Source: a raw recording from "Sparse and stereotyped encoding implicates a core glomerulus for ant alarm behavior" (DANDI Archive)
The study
The authors image odour-evoked calcium signals in the antennal lobe, the brain's first smell centre, of living clonal raider ants (Ooceraea biroi). They ask how alarm pheromones are represented across glomeruli and how alike this is between individuals. Ants received alarm pheromones, general odorants or paraffin oil (negative control).

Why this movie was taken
It is one of many recordings, from the unilateral alarm pheromone set. A worker 97-104 days into adulthood received the alarm pheromone 4-methyl-3-heptanol (48%) from 2.3 to 7.3 s. GCaMP6s is expressed in olfactory sensory neurons (ObirOrco-QF2, 15xQUAS-GCaMP6s; ie1-DsRed also present) and brightens as calcium rises. Right antennal lobe, two-photon; up is lateral, right anterior, though the picture may be rotated or mirrored. Left: fluorescence, dim planes brightened. Right: largest dF/F among planes against the first two volumes, black 0% or less to white +215%; falls are not shown, and movement or depth drift can cause speckle, patches or bright edges. Both are maximum projections of 8 of 33 planes (35-140 µm deep, 15 µm apart), so depths overlap. Sideways shifts were corrected per plane; bleaching was not. 40 volumes, about 1.2 s apart, 0-47.18 s; 0.385 µm per pixel.

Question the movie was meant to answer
Does calcium signal in the antennal lobe change around the odour pulse, and if so where, when and for how long?

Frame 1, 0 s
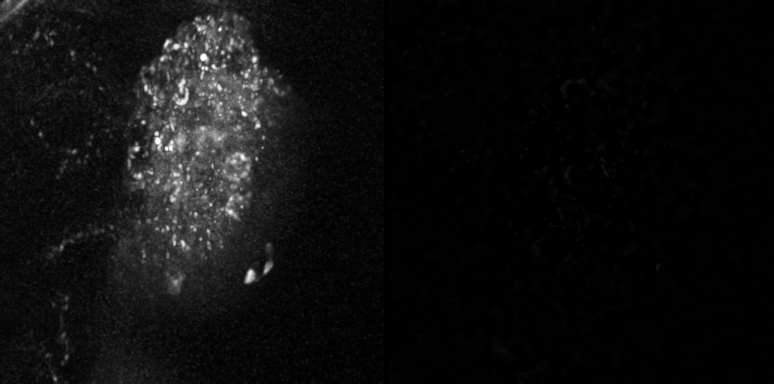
The antennal lobe is at rest, 2.3 s before the alarm pheromone arrives. Olfactory sensory neurons in the antenna send axons here, and in insects generally, neurons carrying the same odorant receptor converge on one or a few glomeruli, where they synapse onto projection neurons and local interneurons. Clonal raider ants have around 500 glomeruli, so many small input channels are packed into this lobe.

GCaMP6s sits only in Orco-expressing sensory neurons, so the movie reports input arriving at glomeruli, not the output of projection neurons. When 4-methyl-3-heptanol binds its receptors, those neurons should fire and calcium should enter their terminals. The test is whether few or many glomeruli respond, and for how long.

For now, resting indicator outlines the lobe as an elongated mass of dense puncta and diffuse neuropil, probably sensory axons and terminals, with a few ring-like profiles that may be glomerular rims. Brightness here mixes indicator level with resting calcium, so bright spots need not be active neurons; those outside the lobe could be autofluorescent tissue or other labelled cells. The dF/F map is almost empty, as it must be when this volume is half of its own baseline, so it cannot by itself exclude steady spontaneous firing.

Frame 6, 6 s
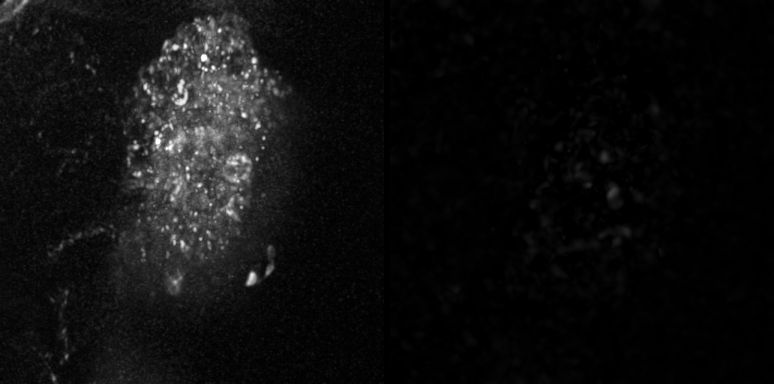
A small part of the olfactory input is probably becoming active, but the evidence is still weak. Since the odour began at 2.3 s, modest dF/F rises have appeared inside the lobe, mostly in its half containing the ring-like profile. The most convincing is a compact patch beside that profile, about the size of a small glomerulus: it recurs in nearly the same place from 2 s and is clearest at 6 s. If real, it would fit sensory neurons sharing a receptor tuned to 4-methyl-3-heptanol, with spikes opening calcium channels in their terminals.

Most of the lobe stays near baseline, and resting fluorescence looks almost unchanged, which argues against a strong, lobe-wide input. Fainter patches shift between volumes, so noise or slight depth drift could produce them. Odour onset also nearly coincides with the end of the baseline volumes, so the first speckle at 2 s cannot be credited to odour by timing alone. Persistence or decay after 7.3 s will be the better test.

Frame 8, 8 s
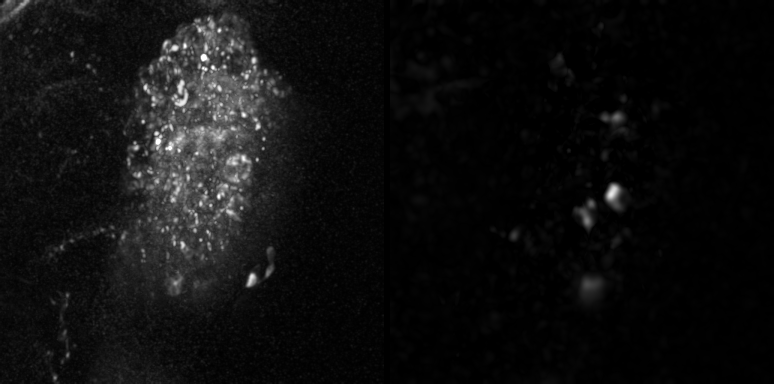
A sparse set of olfactory inputs now responds clearly, strengthening the case for the patch beside the ring-like profile. That patch grew at 7 s and by 8 s its core approaches the top of the +215% scale. A neighbour, a more diffuse patch at the lobe's far end, and a cluster beyond the core toward the opposite end have also risen, with weaker spots elsewhere. These compact shapes suggest a few glomeruli, each fed by sensory neurons sharing a receptor, with calcium entering their terminals as they fire. Most of the lobe stays near baseline.

The steep rise straddles odour offset at 7.3 s, but the main patch was already climbing at 6 and 7 s, so a pure offset response is unlikely. GCaMP6s is slow, but that alone hardly explains a lag of about 5 s; delayed vapour arrival at the antenna is likely. A similar clonal raider ant olfactometer had a 3 s delay in redirecting air through the odour vial (PMC11265976), though these stimulus times may already allow for it. The faint streak outside the lobe may reflect slight movement, but movement would hardly favour the same few patches as they grow across volumes.

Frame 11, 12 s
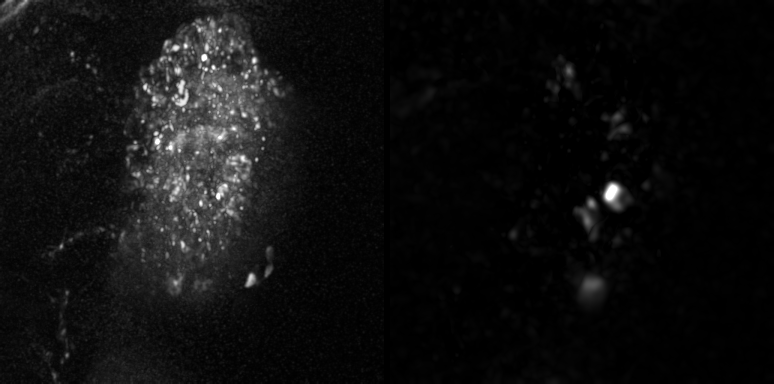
The strongest input channel is still active about 5 s after odour offset, and it has gained calcium since 8 s. The core of the patch beside the ring-like profile passes the +215% ceiling by 10 s, and its saturated area more than doubles by 12 s. Matching puncta now brighten in the fluorescence itself. The ceiling hides the true peak. Slow GCaMP6s decay could prolong a response but would not readily produce this continued rise, so the sensory neurons are probably still firing, perhaps because vapour lingers at the antenna or receptors release the ligand slowly.

Other inputs follow different courses. The neighbouring patch and the diffuse far-end patch hold roughly steady, a weak cluster near the lobe's opposite end strengthens, and the cluster between them and the core dims by about half after 10 s. Such differences suggest separate receptor channels with different sensitivity or adaptation, though drift could affect the weakest spots. Most of the lobe remains near baseline, so the response is prolonged without becoming widespread.

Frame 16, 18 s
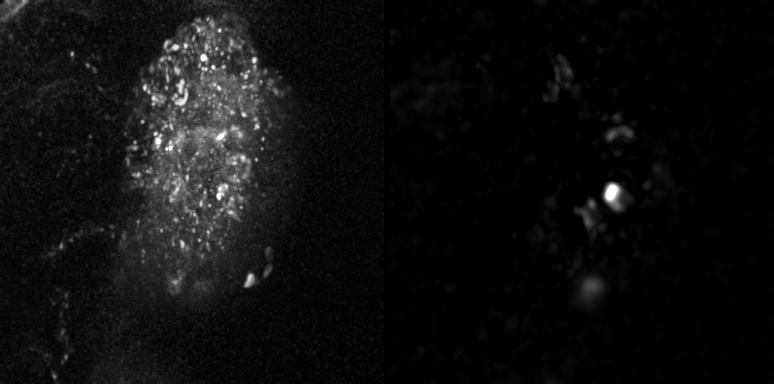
The strongest input channel now holds a sustained plateau rather than recovering: the core beside the ring-like profile stays above the +215% ceiling to 18 s, nearly 11 s after odour offset, and matching puncta remain bright in the fluorescence itself. GCaMP6s alone would normally have decayed substantially by now, so calcium in these sensory terminals is probably still high, through lingering vapour, slow ligand release or prolonged firing. Slow calcium clearance could contribute, and the ceiling could conceal a modest decline.

Weaker inputs are diverging. The neighbouring patch and the diffuse far-end patch fade slightly, as expected if their sensory neurons are less sensitive or adapt faster, although bleaching could add to the fall. The cluster that dimmed after 10 s keeps fading, while a separate arc about 6 µm away on its core side, faint since 8 s, strengthens by 17-18 s over a brightening bar of puncta. Growing input along a glomerular rim is possible, but its changing shape makes depth drift a serious alternative. No new strong patch joins, so the response remains sparse.

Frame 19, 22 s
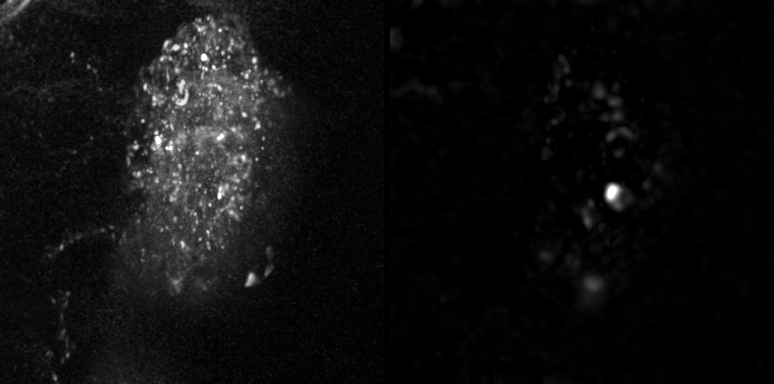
The strongest input channel stays active but may be starting to recover. Its core remains above the +215% ceiling at 22 s, nearly 15 s after odour offset, yet the saturated area has shrunk by about a third since 18 s and the patch's dimmer flank fades. This would fit falling calcium in the sensory terminals as firing wanes, though bleaching could contribute. The neighbouring patch and the diffuse far-end patch fall further, so the weaker channels seem to be declining too.

The pale ring-like profile beside the core is also losing fluorescence, roughly an eighth since 7 s, while the lobe as a whole has barely dimmed. The dF/F map cannot show such falls. Lower resting calcium in one glomerulus is possible, but local bleaching or a depth shift would look the same.

Faint spots near the arc-shaped cluster and elsewhere in the lobe brighten by 21-22 s. Late recruitment of weakly tuned glomeruli is possible, but a streak outside the lobe also appears at 21 s in both fluorescence and dF/F. That favours slight tissue movement or depth drift for these spots.

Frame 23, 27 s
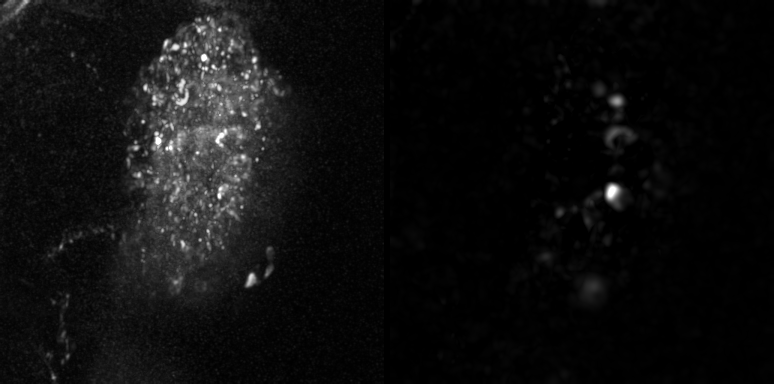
The main input channel remains active almost 20 s after odour offset, while recovery is only gradual. Its core is still above the +215% ceiling at 27 s, but the saturated area narrows by more than another third, and the neighbouring patch and the diffuse far-end patch keep fading. Calcium in these sensory terminals is probably clearing slowly while residual firing wanes, with bleaching possibly adding to the fall.

The arc-shaped cluster instead broadens from 24 s into a nearly closed rim around a dark centre, and a compact spot beyond it strengthens from 23 s and then holds. Late calcium entry along a glomerular rim could do this. However, the underlying puncta change from a short bar to a hook at 24 s, so a small depth shift is at least as likely for the arc. The spot emerged within one or two volumes, just as the neuropil texture shifted, so its later steadiness fits a lasting depth offset as well as a weak, late input. The streak outside the lobe has faded, and activity stays sparse.

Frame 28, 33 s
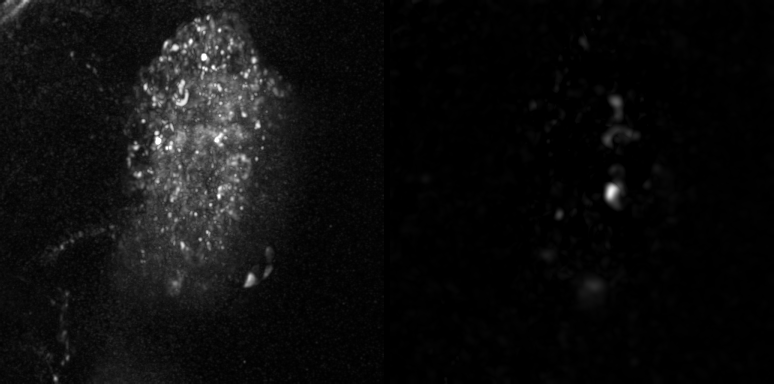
The main input channel is now recovering more clearly, but slowly. Its core keeps its position while the saturated area keeps shrinking, and by 31-33 s all of it lies just below the +215% ceiling, about 25 s after odour offset. Matching puncta in the fluorescence dim too, whereas both ring-like profiles and most puncta at the lobe's edge hold steady over these seconds, so local calcium decline explains this better than uniform bleaching. Calcium in these sensory terminals is probably clearing as residual firing wanes; a small depth shift could contribute.

Weaker signals are also fading. The neighbouring patch thins to a curved trace and is close to baseline by 33 s, apart from a brief flicker at 31 s, when the neuropil texture shifts more than at any other time since odour onset. The arc-shaped cluster dims. The compact spot beyond the arc holds until 31 s, then drops and stretches at 33 s, which weakens the case for steady late input. A faint curved signal emerging next to the core from 30 s could be weak recruitment, but depth drift is at least as likely.

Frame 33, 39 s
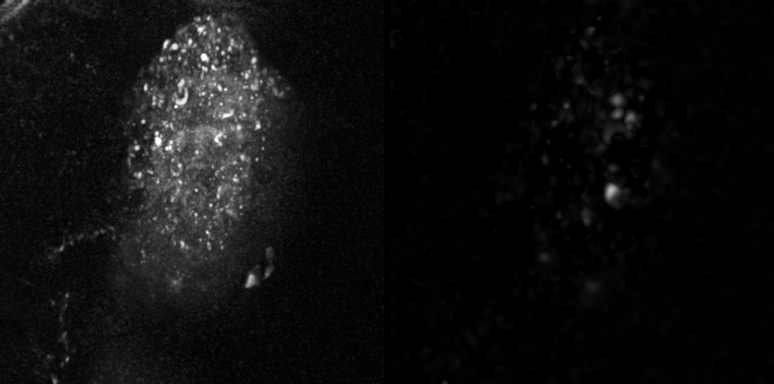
The main input channel keeps recovering slowly and is still well above baseline about 32 s after odour offset. Its core touches the ceiling once more at 34 s, then stays entirely below it, so the decline is directly readable: the brightest part falls to about +150%, some 70% of the scale, by 39 s. Such slow decay outlasts GCaMP6s kinetics alone, so calcium in these terminals is probably sustained by waning residual firing or slow clearance, with bleaching and depth drift possibly adding to the fall. The diffuse far-end patch is nearly back to baseline, so that weaker channel has little signal left.

Near the lobe's other end, the arc dims and breaks up by 38-39 s, while a small spot appears beside the compact one from 36 s and strengthens. The neighbouring patch, at baseline since 33 s, faintly reappears at 39 s. Late input is possible, but faint speckle also spreads through the lobe and the underlying puncta change pattern, favouring depth drift. I therefore see no convincing new glomerular recruitment.

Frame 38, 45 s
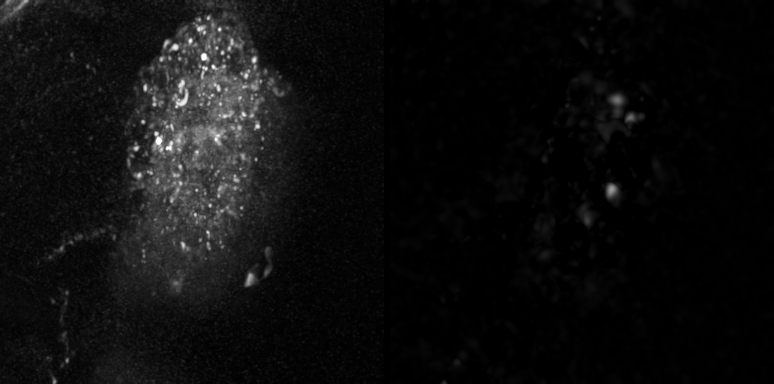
The main input channel is still recovering slowly and has not returned to rest by 45 s, almost 38 s after odour offset. Its core stays in place while peak dF/F slips from about 70% to 60% of the scale, and the dim shoulder beside it fades almost completely. Calcium in these sensory terminals is probably still clearing against weak residual firing, with bleaching adding to the fall. The neighbouring patch holds the faint level at which it reappeared at 39 s, while the diffuse far-end patch is now essentially at baseline. A return after several seconds at rest is unlike simple decay, so the neighbour's late signal may be a depth effect.

Near the lobe's other end, two compact spots persist at moderate brightness, and a faint sheet around them changes outline between volumes. Their persistence fits weak late input, but a lasting depth offset would also keep them bright, so I leave them unassigned. Speckle elsewhere thins after 40 s, as expected if much of it was movement.

With little recording left, the evidence supports one strong, prolonged input and a few weaker ones, not lobe-wide activation.

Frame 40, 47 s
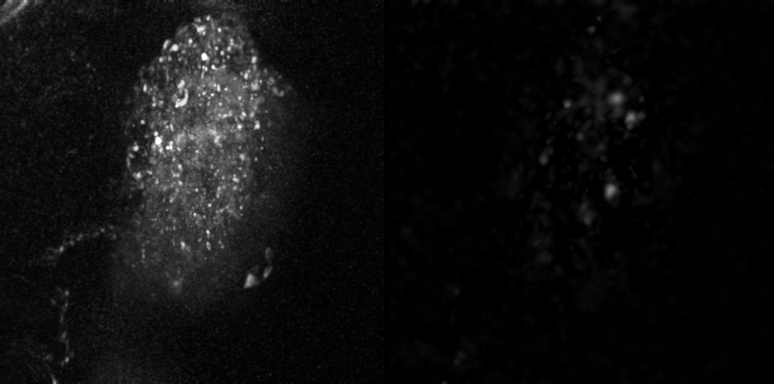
The main input channel ends the recording still active, almost 40 s after odour offset. Its core keeps its place and dims further, to about half the scale or roughly +105% at its brightest, so calcium in these sensory terminals is still falling. The neighbouring patch stays faint. The two compact spots near the lobe's other end hold their level, so they now nearly match the fading core.

A few small spots elsewhere in the lobe strengthen over the last two volumes. Fine speckle returns through the lobe at the same time and the underlying neuropil shifts in texture, so slight depth drift explains them better than new sensory input. The pale ring-like profile beside the core has lost about a third of its resting fluorescence, far more than the lobe as a whole, a fall that the dF/F map cannot show.

Overall, 4-methyl-3-heptanol was followed by one strong, compact calcium rise and a few weaker ones. The rise became clear by about 7-8 s, saturated the scale from 10 s to about 30 s, and never fully recovered. That fits sparse coding by a few glomeruli. The core and far-end patches recur in a second recording of this ant with the same odour, but proving odour specificity would still need the paraffin oil control.

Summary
Olfactory sensory neurons carry odour signals from the antenna to antennal-lobe glomeruli; in insects generally, neurons sharing a receptor converge there. GCaMP6s reports calcium in these input axons, not projection-neuron output. At 0 s the lobe was at rest. 4-methyl-3-heptanol was given from 2.3 to 7.3 s, and weak, uncertain rises appeared by 6 s. By 7-8 s one compact patch had risen steeply, probably as sensory terminals fired and admitted calcium. Its core exceeded the +215% ceiling from about 10 s to 30 s, then declined but was still near +105% at 47 s. A neighbouring patch and a diffuse patch at one end of the lobe responded more weakly; the neighbour was near baseline by 33 s before a faint, doubtful return at 39 s, and the diffuse patch by 39-45 s. Late, compact spots near the opposite end remain unassigned. Most of the lobe never rose clearly, in line with the sparse alarm-pheromone responses reported in this species (PMC11265976). Lingering vapour, continued firing or slow calcium clearance could explain the long response; bleaching and depth drift limit its measured decay.

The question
Yes, in a few places. Calcium signal rises after odour onset in one compact patch, between the lobe's centre and one side, with weaker rises in a neighbouring patch and a diffuse patch at one end. The 0 s frame shows the quiet baseline, 12 s the strong, sparse response, 22 s its persistence, and 39 and 47 s its incomplete recovery. The main rise is clear from 7-8 s and lasts at least until recording ends at 47 s. A second recording of this ant with the same odour shows the same core and diffuse patch with the same delay, but not the neighbour or the late spots. Two other ants given this odour also show a strong compact patch rising at about 8 s. The true peak is hidden by the ceiling, and falls are not shown. Without a paraffin oil recording pheromone specificity is unproven, and 8 of 33 overlapping planes cannot give a reliable glomerulus count.

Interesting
1. The main input stays high almost 40 s after odour offset. In Drosophila, most sensory-axon responses returned to baseline within a 20 s recording (PMC5960692), so these neurons may keep signalling alarm after a brief pulse. I am confident it persists, because it recurs in the second recording, but unsure why. Measure vapour with a photoionisation detector, record antennal spikes, and repeat with general odorants and lower doses.

2. Inputs recover at different rates: the diffuse far-end patch nears baseline while the main core remains active, here and in the second recording. Receptor channels may differ in sensitivity or adaptation, so their ratio could carry time since exposure. Moderately sure, because the core's clipped peak and possible indicator saturation can make a strong response look slower. Test with repeated pulses, a dose series and separate planes.

3. The main patch has a bright core and a dimmer shoulder that fades almost completely by 45 s, and both recur in the second recording. This could be two neighbouring glomeruli or uneven input within one. Beside it, a pale ring-like profile loses about a third of its fluorescence; it dims in all three recordings of this ant that I compared, one with 4-methyl-3-heptanone. A fall in resting calcium, bleaching that recovers, or repeatable depth drift could do this. Low confidence. Test with all 33 planes, three-dimensional registration, a glomerular boundary stain and an odour-free recording.

